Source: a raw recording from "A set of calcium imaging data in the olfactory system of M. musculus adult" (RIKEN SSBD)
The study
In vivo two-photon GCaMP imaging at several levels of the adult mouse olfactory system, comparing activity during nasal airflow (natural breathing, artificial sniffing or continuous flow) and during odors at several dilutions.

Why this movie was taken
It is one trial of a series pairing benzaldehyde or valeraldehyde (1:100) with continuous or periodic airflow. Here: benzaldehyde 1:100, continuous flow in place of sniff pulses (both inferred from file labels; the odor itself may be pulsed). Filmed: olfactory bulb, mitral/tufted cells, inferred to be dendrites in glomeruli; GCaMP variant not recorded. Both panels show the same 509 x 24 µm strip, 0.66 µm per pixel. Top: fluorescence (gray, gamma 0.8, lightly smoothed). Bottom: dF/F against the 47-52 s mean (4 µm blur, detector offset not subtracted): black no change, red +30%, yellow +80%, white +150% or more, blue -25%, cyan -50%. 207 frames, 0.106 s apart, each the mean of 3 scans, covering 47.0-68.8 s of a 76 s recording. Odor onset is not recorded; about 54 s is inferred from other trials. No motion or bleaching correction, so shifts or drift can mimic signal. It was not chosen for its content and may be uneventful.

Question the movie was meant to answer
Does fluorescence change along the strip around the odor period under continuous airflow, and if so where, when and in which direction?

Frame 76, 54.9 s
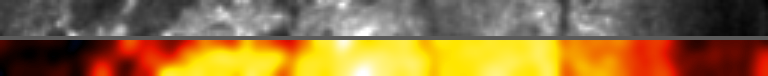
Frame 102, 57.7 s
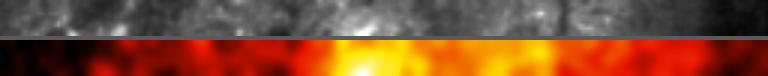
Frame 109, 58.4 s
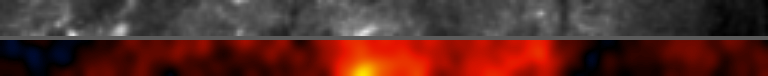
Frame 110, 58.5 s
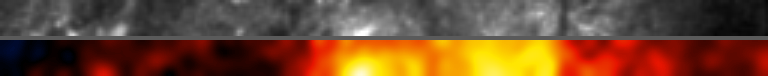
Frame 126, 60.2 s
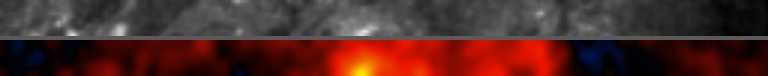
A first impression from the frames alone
One glomerulus-sized territory starts last, peaks at least as high as its neighbours, then nearly drops out while they keep bursting. Seen: this tissue is almost silent at 54.8 s, when its two neighbours are already active. It is among the strongest by 55.0 s, reads only about +15-30% at 55.7-56.3 s, and never recovers through ten bursts, although its neighbours lose little strength. Earlier notes add that its residual bursts peak about 0.1 s late. Established: onset latency and response size often covary with sensitivity, and both receptor adaptation and glomerular inhibition can shorten a response. Inference: late, large and then lost within one pulse does not fit a single sensitivity scale. It looks more like a one-shot gate, such as feed-forward or lateral inhibition recruited by the earlier glomeruli, depolarization block, or strong adaptation of one receptor type. The 55.7 s frame looks displaced, but the collapse persists in undisplaced frames from 56.3 s on.

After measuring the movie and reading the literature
Strong first response collapses; rhythmic airflow partly restores it
In one mouse recording, a patch of the smell centre answers the first puff of odor strongly and then answers later puffs only weakly in steady airflow (4 of 4 trials), but regains about half its strength when the air comes in sniff-like pulses (2 of 2 trials); the cause was not tested.

The cause of this effect is untested: no sensory-terminal imaging, no block of inhibition, no odor or flow traces come with the files. What follows is first what is seen, then what is inferred.

Does one odor-activated territory fire strongly once and then nearly drop out while its neighbours keep following the pulses? Yes. Under continuous airflow, benzaldehyde drives a patch 110-180 µm along the strip to +241%, beginning about half a frame after its neighbours. It then decays over about a second, and bursts 4-10 average +33%, or 0.14 of the first; the two neighbours hold 0.94 and 1.08. This near-drop-out appears in 4 of 4 continuous-flow trials, two odors (0.14, 0.15, 0.22, 0.23). Shifts stay within 2 pixels, and trial 49 shows it without that displacement. Averaging, smoothing and the baseline cannot make it, since it is a ratio within one patch; a wider or deeper part of the patch was not filmed.

The first reader's stronger wording is narrowed. The patch is clearly as high as or higher than both neighbours in 3 of 6 trials, a further territory starts later still and also fades, and the fall is gradual.

In 2 of 2 periodic-flow benzaldehyde trials, the first burst is the same size, but the patch regrows from about +67 to about +120-135% (late/first 0.51, 0.56). Airflow pulsing simply added on does not explain it: after subtracting the pre-odor excursion, late rise over first peak is still 0.27-0.28 against 0.07-0.09. Against a special status for this patch, the territory beside the dark gap also gains in periodic flow, and the fading territory at 425-465 µm gains in burst rise though not in peak ratio. A difference in delivered odor therefore remains possible, although the neighbour at 215-278 µm is unchanged.

Persistent bursts and regrowth argue against a permanent gate or depolarization block. I favour rapid territory-specific adaptation, mostly inherited from sensory input with possible glomerular inhibition (inference, about 60%). Regrowth during ongoing pulses argues against one simple adaptation process. An apparent skipped second pulse did not survive correction for indicator decay in continuous trials.

Glomerulus-specific adaptation over successive inhalations is known: PMC8059884 shows it in glutamate input and matching mitral/tufted calcium. What is left, for one territory in apparently one field, is its dependence on continuous versus periodic air. The probable source, Iwata and colleagues 2017, could not be opened, and the file name points to its Figure 8 or S8, so even this may be plotted already. The decisive test is terminal imaging in both modes with odor measured at the nostril.

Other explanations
1. Feed-forward or lateral inhibition recruited by earlier glomeruli (about 25%, alone or as main part). For: T3 starts about 50-130 ms after T1 and regrows in periodic flow. Against: T1 absolute late rise is the same in both modes (69-71 and 70) while T3 differs about fourfold. No inhibition was imaged.
2. Depolarization block (about 5%). For: large first response. Against: fluorescence falls near baseline and pulses persist.
3. Permanent one-shot gate (below 5%). Against: bursts 3-10 above noise in 6 of 6 trials and regrowth in 2.
4. Movement or focus loss (below 3%). Against: shift at most 2 px, worst pattern correlation 0.82 (frame 83), and replication without displacement. Axial motion was judged only from static pattern.
5. Out-of-focus light or neuropil adding to the residual (about 10%, residual only). For: low amplitude. Against: structured late map peaking within T3, and a 100-128 ms lag behind T1 in continuous trials that scattered T1 light would not have.
6. For the airflow contrast: different dose, wash-out or trial time. Not excluded. For: T4 is also larger in periodic flow (late/first 1.38, 1.36 against 0.84, 0.81), and T5 burst rises are larger (15 against 10 absolute units). Against: T1 late rise unchanged; numbering runs continuous, periodic, continuous, though the last pair used another odor.
7. Airflow-driven pulsing added to a collapsed odor response. Tested: subtracting the pre-odor excursion lowers the contrast but leaves T3 late rise/first peak at 0.07, 0.09 continuous against 0.27, 0.28 periodic. Non-additive interaction is not tested.

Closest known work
Nearest: PMC8059884 (passages read). Glutamate onto mouse M/T dendrites with artificial inhalation at 2 Hz; glomeruli show adapting, facilitating or suppressive changes over successive inhalations and varied onset latency; most adaptation at the highest concentration; M/T calcium follows glutamate input (r 0.87-0.90 for this index). Same: glomerulus-specific loss after the first pulse. Left as new: the contrast between continuous and periodic airflow in one territory, not found in the passages read.
PMC8578712 (passages read): adaptation after the first inhalation is reduced by blocking postsynaptic activity; no airflow-mode comparison seen.
PMC9145232 (passages read): M/T coupling to odor pulses with total flow constant; no airflow-mode comparison seen.
PMC3027679 (passages read): rat M/T odor responses depend on nasal flow rate; continuous clean flow imposes no rhythm; no per-glomerulus adaptation seen.
PMC4585128 (abstract and introduction): habituation after 30 s odor attributed to sensory neurons.
PMC13116878 (passages read): airflow responses vary between glomeruli; no odor-pulse trains.
PMC6474342 could not be opened.

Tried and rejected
Displacement: rejected as cause. Saturation: rejected. Scatter from T1: insufficient. 'T3 skips pulse 2 entirely': rises of 0, 0, 5, 6 points in the 4 benzaldehyde trials looked like skipping, but in continuous trials decay correction with 0.60-0.72 gives anything from below zero to 0.9 of later bursts, and in valeraldehyde burst 2 mostly equals or exceeds later bursts; dropped. 'T5 not rescued': narrowed, because its burst rise increases in periodic flow. The 0.1 s lag as a general property: rejected, 16-17 ms in periodic trials. Some half-rise times for periodic trials in a check used the wrong first burst and were replaced by a check. 
Processing: averaging 3 scans and smoothing over 4 µm blurs latency and edges but cannot create a fourfold loss in a 70 µm patch; dF/F baseline choice cancels in the ratios; the 47-68.8 s excerpt covers the whole train. A single 24 µm strip cannot show the rest of the territory, so a wider or deeper part might not collapse.

